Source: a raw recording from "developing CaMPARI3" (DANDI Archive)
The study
CaMPARI is a fluorescent calcium sensor that violet light converts permanently from green to red while calcium is high. It also dims reversibly when it binds calcium, the opposite sign to GCaMP. To develop CaMPARI3, the authors expressed CaMPARI1 and candidate variants in mice with viral vectors and compared them by two-photon imaging of living visual cortex.

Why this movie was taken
It is one of many recordings in that comparison, here of CaMPARI1 from a local AAV injection (mouse C10, P60, primary visual cortex, 100 µm deep by the recording's name), after photoconversion. Excitation was 950 nm. Left: fluorescence, where active neurons should get darker. Right: the same area, with the fall below each pixel's 85th percentile in the clip, in noise units, shown as white. The clip runs 0 to 39.73 s in 150 frames, each averaging 8 raw frames (raw 1-1200 of 9640), smoothed in time and space, so fast events are blurred. The excerpt was placed using the authors' traces and is not a random sample. Motion and bleaching are uncorrected; movement, bleaching, stray light or vessel shadows can also appear on the right. Spatial scale, any stimuli and the colour channel are not stated; orientation may be rotated or mirrored.

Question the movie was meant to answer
Does CaMPARI1 fluorescence in this field change over time, where, and can any change be told apart from movement, bleaching or noise?

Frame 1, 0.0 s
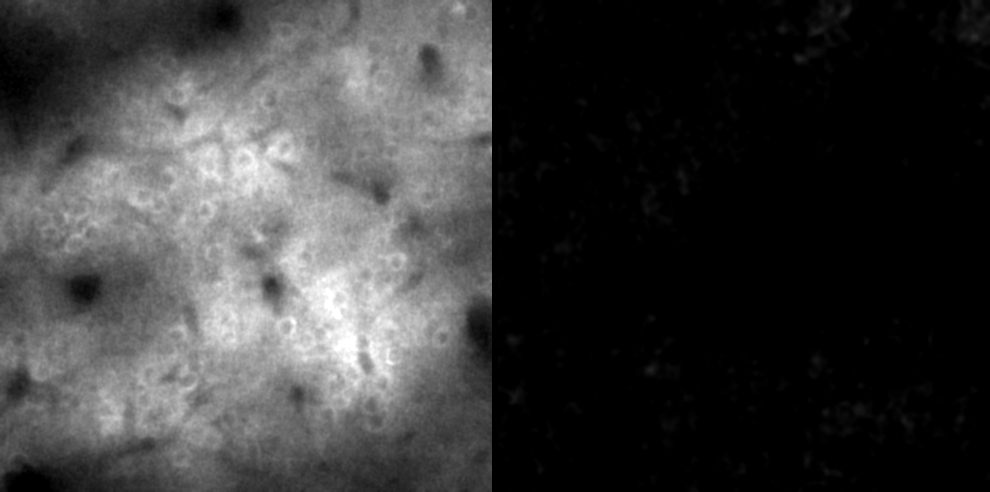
These are neurons of mouse visual cortex, probably upper layer 2/3 at the stated depth, expressing CaMPARI1 after AAV delivery. The sensor fills the cytoplasm but is largely kept out of the nucleus, so many cell bodies appear as bright rings with darker centres. The haze between them is neuropil, the out-of-focus and unresolved dendrites and axons of many cells. Blood vessels carry no sensor and leave dark round or elongated gaps. Expression looks uneven, although overlying vessels may account for some of the shading.

When a neuron fires, calcium enters through voltage-gated channels, binds the sensor's calmodulin and dims its fluorescence; pumps and exchangers then clear the calcium and brightness returns. The recording tests whether this reversible dimming can be seen in cells or neuropil. It is separate from the earlier permanent photoconversion, which recorded calcium during violet light.

Now almost all the tissue is near its own upper brightness for the clip: the fall map is nearly black, with faint patches mainly toward the margins and none outlining a cell body. That fits low calcium across most of the field, but it is also what unbleached tissue would show at the start, so the resting state is provisional.

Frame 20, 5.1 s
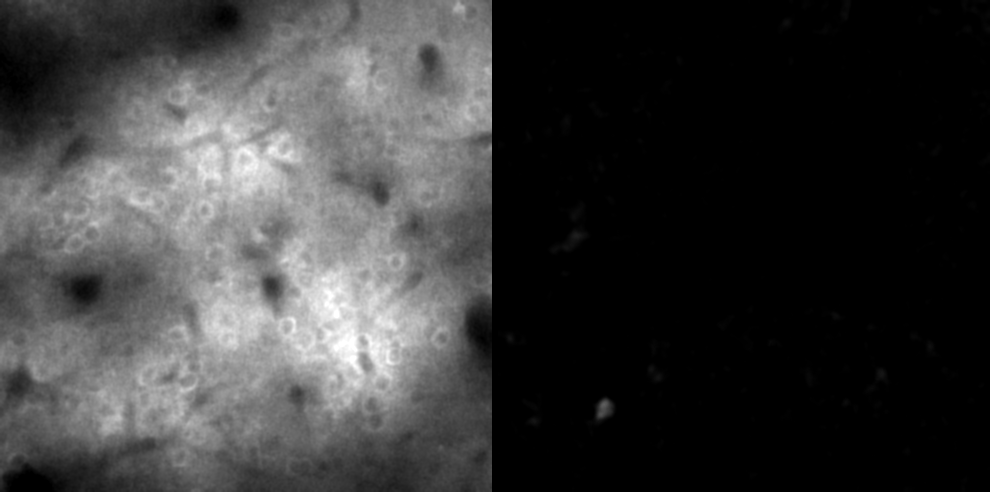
One neuron has probably raised its calcium while most neighbours stayed near rest. A cell-sized site among the ring-shaped cells begins to dim just before 2 s and is about 11% darker than its surroundings by 3.7 s. Its ring can be followed in the fluorescence: the rim fades into the haze, as expected if sensor in the cytoplasm has bound calcium. The dimming eases to about 8% by 4.8 s and then starts to deepen again by 5.1 s, so this may be two bursts of spikes rather than one burst and a clean recovery.

Bleaching is a poor explanation, because it would not pick out one cell and then begin to reverse, and the tissue hardly moves sideways. A fainter group of falls nearby and another among clustered cells farther up are too weak to call activity.

A second, broader change has also begun. Most tissue stays within about 1-2% of its starting brightness, but a band near the central vessel, and the tissue along the vessel at the field's edge, lose about 7% together from about 2.5 s. The fall map hides this because both were above their reference level at the start. Tissue beside a sensor-poor vessel dimming in step with the band suggests a shared vascular cause, such as an overlying vessel casting a shadow, rather than calcium.

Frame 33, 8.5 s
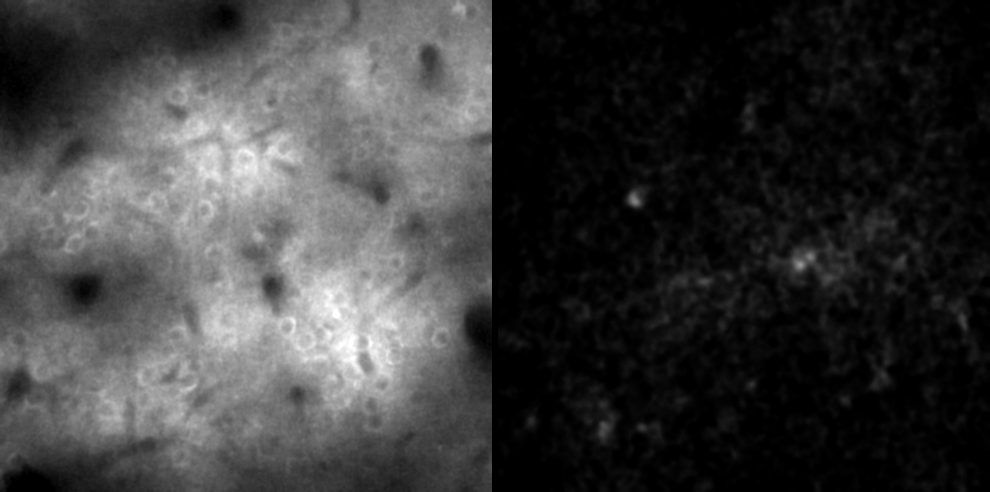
The cortex switches state near the end of this interval: after several seconds with one active cell, a field-wide dimming and several compact ones begin together. Before that, the first neuron dims a second time at about 5.3-5.9 s and then recovers slowly. It is still about 4% darker than its surroundings at 7.5 s and near baseline by 8.5 s, as expected when calcium is cleared and the sensor lets it go.

The band across the middle of the field keeps dimming slowly, in step with the tissue along the vessel at the field's edge, until both have lost about 10% by 7.7 s. It becomes visible in the fall map only now, once it drops below the reference level, so this is not a new onset of neuropil calcium.

From about 8.0-8.3 s tissue throughout the field dims faster. A bright ring at the edge of the clustered cells darkens by about 12% by 8.5 s, and a site adjoining the first neuron and others near rings below and above the band begin to darken too. Shared input to several neurons and to the neuropil would produce this. Bleaching would not start so abruptly, and a drop in illumination would not darken some cells several times more than others.

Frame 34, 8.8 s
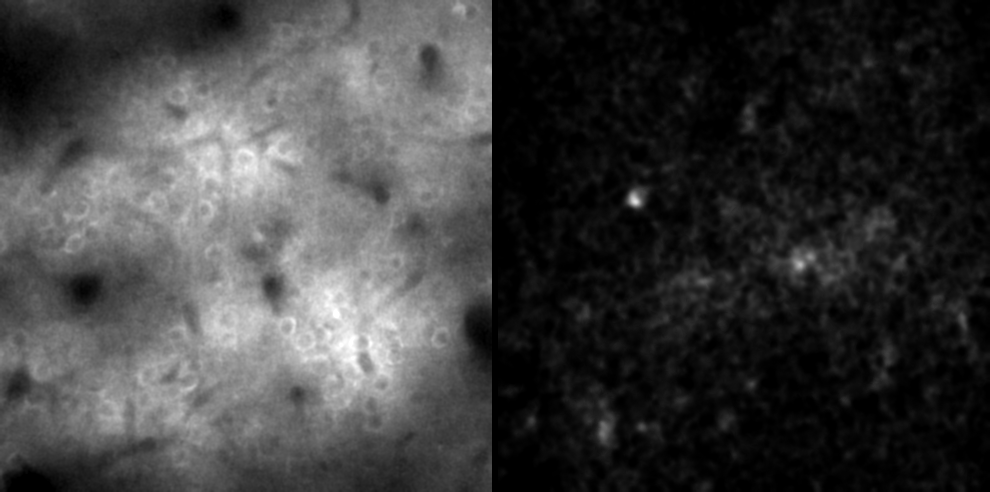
The neuron at the edge of the clustered cells is now the fastest-changing place in the field, which strengthens the case that it is firing and its calcium is still climbing. Its fall deepens clearly between 8.5 and 8.8 s and stays confined to about one cell body. Its ring can be identified in the fluorescence: the bright side is sinking into the background while adjoining rings keep theirs. Calcium entering with each spike of a burst would add up like this, because clearance is slower than entry, although smoothing in time also stretches the onset.

The surrounding tissue also loses about another 1% in this single step, close to the fastest shared decline so far, and the band dims by a similar amount on top of its earlier fall. Neuropil driven by the same input would do this; a vessel or illumination change could add to it. Neither would darken one cell so much more than its neighbours. The tissue along the vessel at the field's edge also keeps dimming, so a vascular or movement contribution there is not excluded.

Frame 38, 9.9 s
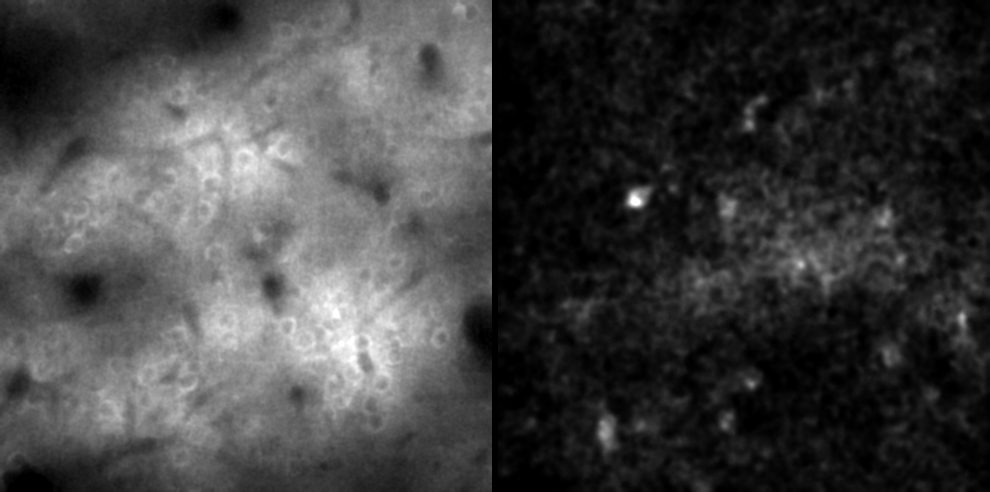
Several neurons now appear to be active together. The ring at the edge of the clustered cells is deepest at about 9.6 s, some 22% darker relative to its surroundings, and by 9.9 s it is holding near that level, as if calcium entry and clearance were close to balance. A site adjoining the first neuron, apparently a different cell, reaches about 10%, two small sites near rings below the band reach about 6-9%, and one near the band's upper edge about 7%. All began within about half a second of one another, which fits shared input. Another, strand-like fall above the band borders a vessel and could be a neuronal process or a vessel edge.

Tissue outside the band is about 6% below its starting brightness by 9.6 s and has stopped falling. The dimming scales with brightness and involves rings and haze alike, so added stray light does not explain it. It could be a broad neuropil response, but in V1 expressing plain GFP, changes in blood vessels can lower apparent fluorescence broadly too (PMC12119086).

The band stands about 11% below that shared level. Within it, cell structure fades by about the same fraction as the haze, as under a shadow, which makes selective recruitment of fine processes less likely. The tissue along the vessel at the field's edge keeps dimming with it.

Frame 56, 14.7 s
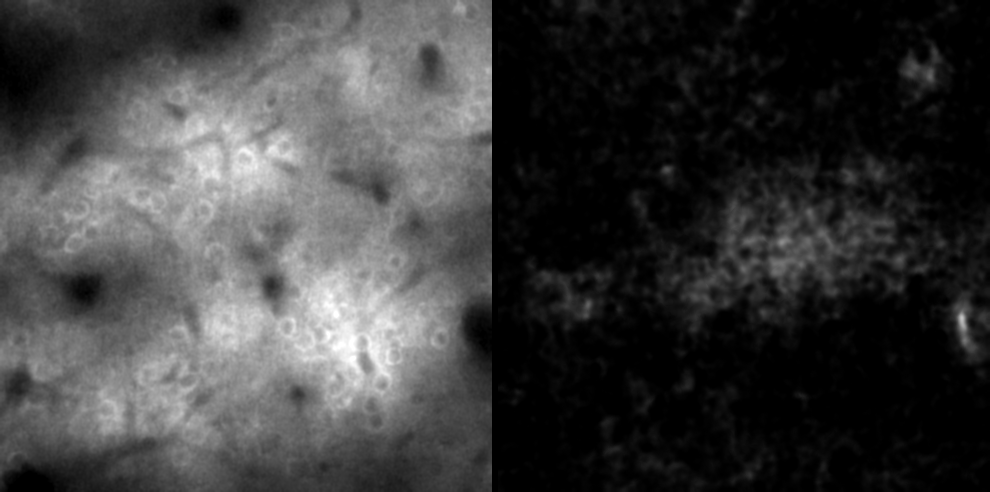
The active neurons have probably stopped their bursts and are clearing calcium. The fall in the ring at the edge of the clustered cells is still about 19% at 10.7 s and 16% at 12.3 s, then eases to about 8% by 13.9 s and 4-6% by 14.7 s, and the bright rim returns in the fluorescence. The smaller sites that dimmed with it recover over the same seconds and are mostly gone by about 13.5 s. Slow release of calcium by the sensor may stretch these tails. Reversal in cell-sized sites makes bleaching unlikely there.

Tissue outside the band also brightens after about 12 s, recovering roughly half of its dimming by 14 s. The band brightens by only about as much, so the extra dimming that defines it stays.

Falls persist along the vessel at the field's edge, around the vessel at the band's far end, and newly around a vessel near the upper margin. The margin of the edge vessel has moved outward into the tissue although the field has scarcely shifted sideways, so a wider vessel is a likely contributor; ring contrast is nearly unchanged, which gives no support to a focus change. Vessel widening, in this plane or above it, would explain the lasting part of the band better than sustained neuropil calcium.

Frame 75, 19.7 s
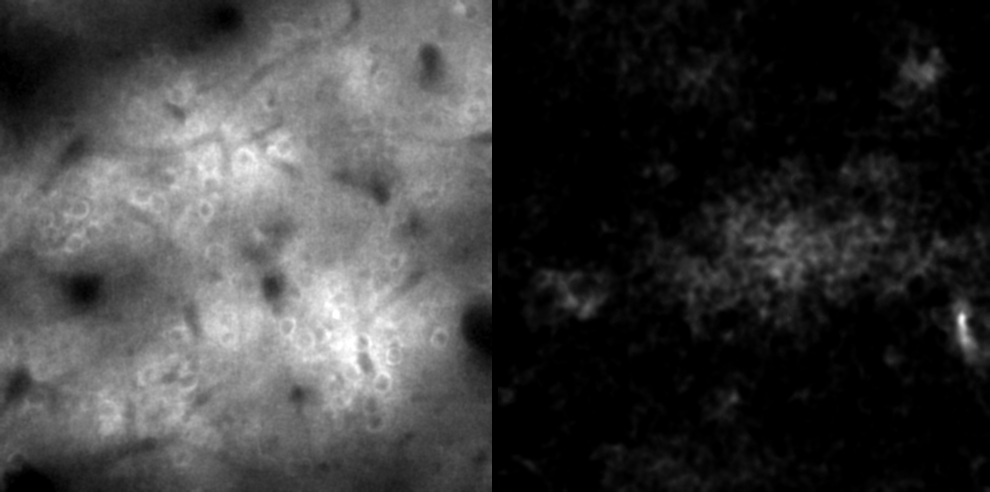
Two neurons probably fire weakly together in this interval. One lies near the earlier active ring at the edge of the clustered cells, the other is a ring-shaped cell below the band. Both begin to dim at about 14 s, fall to about 8-9% below their surroundings at 15-16.5 s, and recover most of that by 19 s. A third, smaller site nearby below the band dims briefly by about 8% at 18.7-19.2 s and is already recovering at 19.7 s, perhaps a short burst in one cell or process. These are much shallower than the strongest earlier fall but confined and reversible, as calcium rises should be.

The band and the rest of the tissue brighten together until about 17.1 s and then dim again slightly by 18.7 s. Since both change by similar amounts, this is a field-wide fluctuation rather than the band switching off and on; the band stays about 12% darker than that shared level throughout. Steady bleaching would not reverse like this.

Tissue along the vessel at the field's edge does not recover at all, and the fall at the band's far end now lies largely over the dark vessel itself. The sensor is absent there, so that dimming reflects vessel or optical change rather than calcium in a cell, and the same probably holds for the lasting part of the band.

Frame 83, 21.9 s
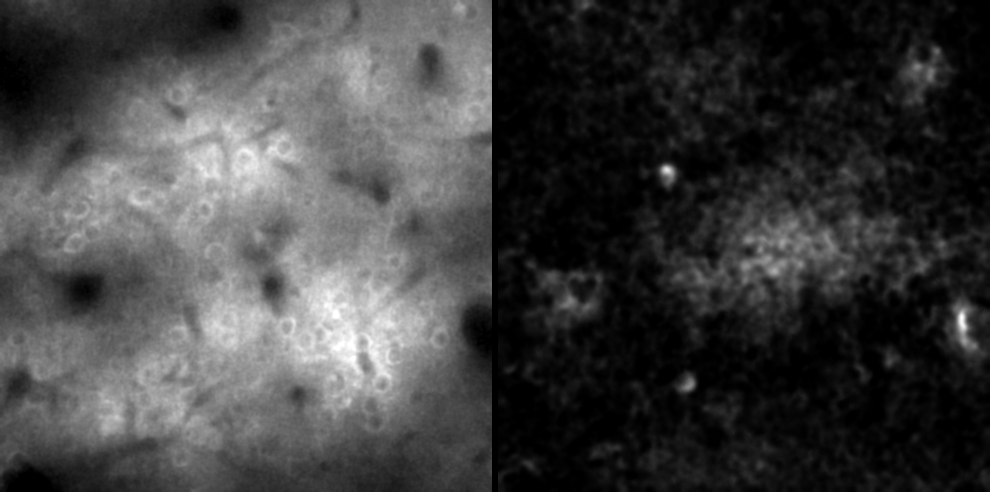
The two neurons that dimmed weakly together earlier now fire more strongly, one near the ring at the edge of the clustered cells and one below the band among ring-shaped cells. Both falls start at about 20.3 s. The upper cell keeps darkening to about 13-14% below its surroundings by 21.9 s, as if spikes were still adding calcium faster than it is cleared. The lower one reaches about 14% by 21.1 s and then stays close to that level. The lower cell's bright rim fades in the fluorescence while neighbouring rings keep theirs, so the crescent-shaped fall follows cytoplasm around a sensor-poor nucleus, and movement is unlikely.

Tissue across the field dims by a further 2% from the same moment. This is 12 s after the onset near 8.3 s. In companion recordings of other mice, and of this one at another depth, field-wide dips recur every 12 s at nearly the same point after the recording's start. That regularity points to something scheduled, most likely a repeated visual stimulus, although the file does not say whether one was shown. Different cells responding on different occasions would fit cells with different stimulus preferences.

The band deepens only by this shared amount, and the persistent falls at vessels do not follow the two cells.

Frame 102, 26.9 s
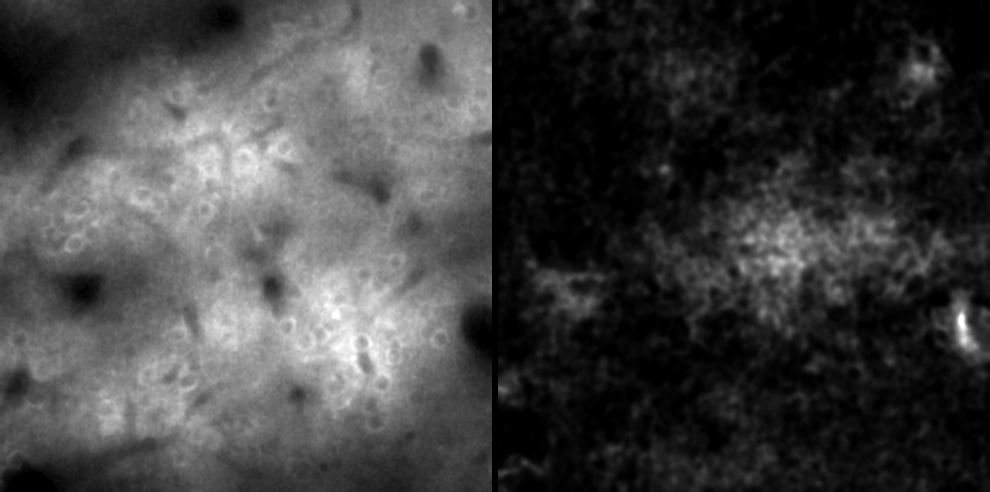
Both active neurons have probably stopped firing and are clearing their calcium. The upper cell's fall peaks near 22.1 s at about 14%, is about 11% at 23.5 s and then declines steadily, with about 4-5% left at 26.9 s. The lower cell holds near 13% until 23.7 s, drops to about half of that by 25.3 s and is nearly recovered by 26.9 s. The steady tails fit calcium clearance and slow release from the sensor. Because the same two cells also dimmed together, more weakly, a few seconds earlier, shared input is better supported than by one coincidence, though two occasions still cannot establish a connection. Brief movement should affect neighbouring rings too, and the vessel-edge falls do not reverse with these cells.

The band stays dim while both cells recover, so it does not follow their firing. Its excess over the surrounding tissue has changed little since about 10 s. Steady bleaching would keep adding to it, whereas a shadow from a vessel that widened and stayed wide would hold like this; the dark core of the vessel at the band's far end is now about a tenth wider than at the start. Some sustained neuropil calcium cannot be excluded.

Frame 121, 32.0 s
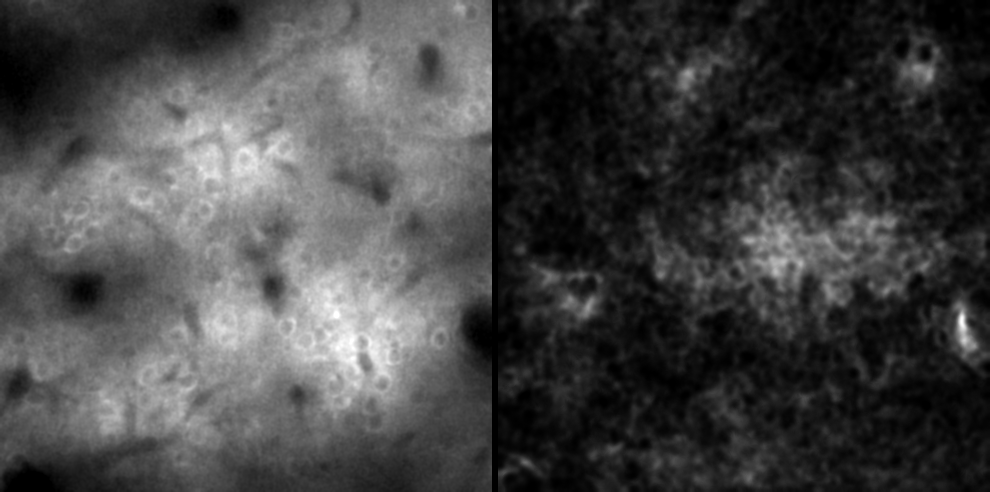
No neuron fires as strongly as the earlier ones in this interval, but one compact site probably becomes active. It lies at the near end of the band, starts to dim at about 29.3 s, reaches about 7% below its surroundings at 30.1-30.7 s and is still about 5% down at 32.0 s. Its fast start and slower partial recovery fit a calcium rise, although no ring can be assigned to it. A diffuse patch nearer the upper margin becomes more compact by 32.0 s, without a clear cellular outline.

From about 29.3 s most of the tissue dims by another 1.5% and stays there, which spreads a weak, grainy fall through the surroundings of the band. Rings and haze lose the same fraction and ring contrast is unchanged, so a shift of the focal plane is not supported. A broad change in neuropil calcium, light delivery or overlying blood could each do this, with some bleaching underneath.

The band shares this extra dimming and otherwise keeps its strength and layout. Falls still trace the vessel margins and leave some sensor-poor interiors dark, as expected if vessels remain wider than at the start.

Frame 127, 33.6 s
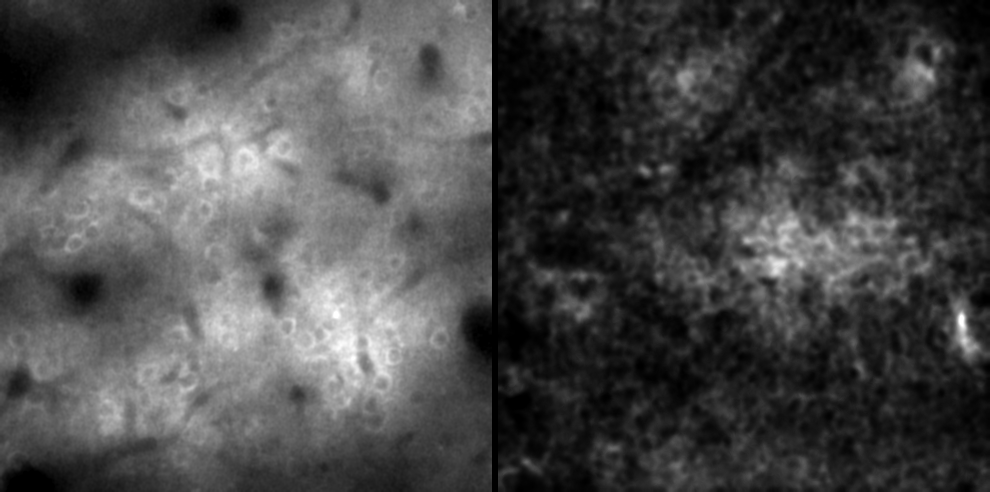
A new compact site among the clustered rings has probably begun to raise its calcium. It starts to dim at about 32.8 s, is about 7% below its surroundings at 33.3 s and is still deepening at 33.6 s. Tissue across the field loses roughly another 1% from about 32.3 s, the third such step at 12 s spacing after those near 8.3 and 20.3 s, and weaker than both. A scheduled input, probably visual, would account for the timing. A small fall near the upper margin also begins at about 33.3 s.

Ring contrast over the field does not change in these seconds, so there is no good evidence that the plane is shifting through the tissue. The falls around the vessels at the band's far end and near the upper margin change shape slightly, which fits small changes in vessel width or position rather than firing.

The band keeps its layout and its excess over the shared level. Within it, one small focus at the near lower edge strengthens from about 32.8 s, but it is weak and matches no ring. A pair of tiny falls beside the upper clustered cells around 32.5 s is also too weak to separate from noise.

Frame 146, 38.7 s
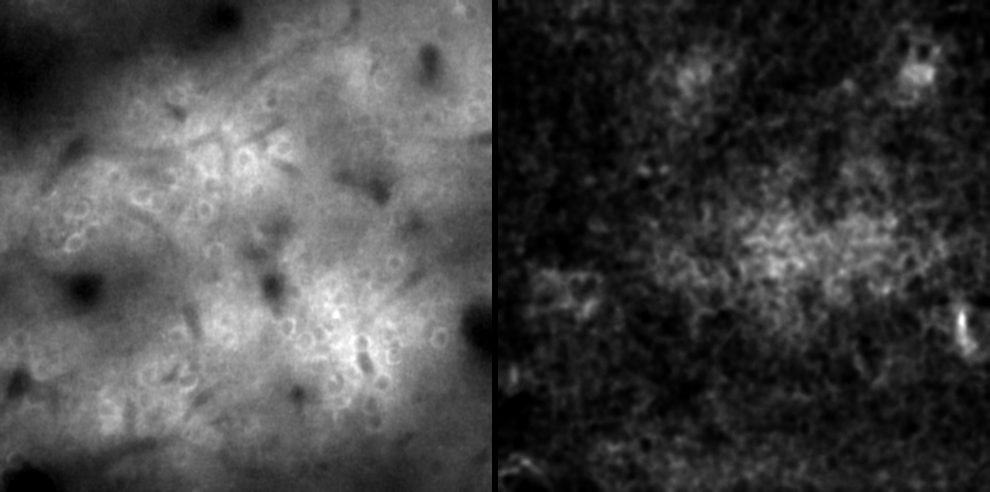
The compact site among the clustered rings, away from the band, goes through a clear calcium-like episode. Its fall deepens to about 11-12% below its surroundings at 35.5-36.0 s, then recovers to about 4% by 38.7 s. This is similar in depth to the first neuron's response and well above the noise. The darkening lies beside a ring rather than neatly around it, so a cell slightly out of focus or a thick process is as likely as that ring's own cytoplasm. A second small site near the upper margin dims by up to about 8% over the same seconds and also recovers, which may reflect shared input.

The band stays dim with the same layout to 38.7 s. The focus at its lower edge softens by 34.4 s, flickers and merges into it, so it gives little support for a local calcium rise. The band's excess over the rest of the tissue is almost what it was at 10 s, which fits lasting shading by a vessel; sustained calcium in fine processes cannot be ruled out.

The fall at the upper vessel becomes more compact by 38.7 s and overlaps the sensor-poor vessel, while the one at the field's edge persists. Altered vessel width or slight displacement explains these better than firing.

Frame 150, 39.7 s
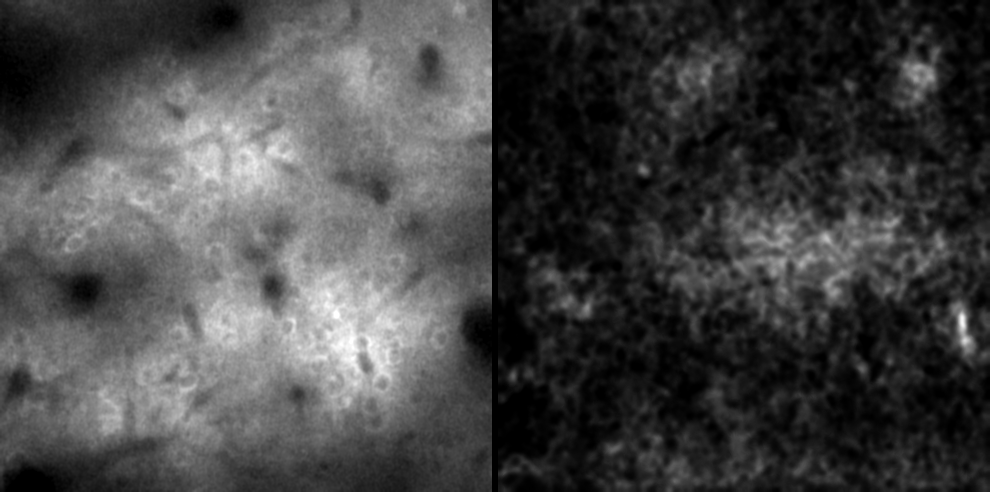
No neuron starts a clear new burst in this last second. The band and the tissue around it brighten slightly together, by less than 1%, so this is a small shared change and not recovery of the band. The fall at the upper vessel also softens while the one at the field's edge persists.

The clip ends with three kinds of signal. Compact dimming came and went in one neuron at about 2-8 s, in a group of sites from about 8.3 s, in two neurons together weakly at 14-17 s and strongly at 20.3-26 s, and in a site among the clustered rings at 33-38 s. Some identifiable rings darkened and returned, so calcium rising and clearing in neurons is the best explanation. Field-wide steps began near 8.3, 20.3 and 32.3 s, partly reversible and evenly spaced, which fits a scheduled input reaching many neurons, with a possible vascular contribution.

The band began by about 2.5 s, was established by about 10 s and never recovered more than the rest of the field. It dimmed with the tissue at the edge vessel and faded cells and haze alike, so a shadow from a widened vessel is more likely than sustained neuropil calcium. Bleaching may underlie part of the small overall decline.

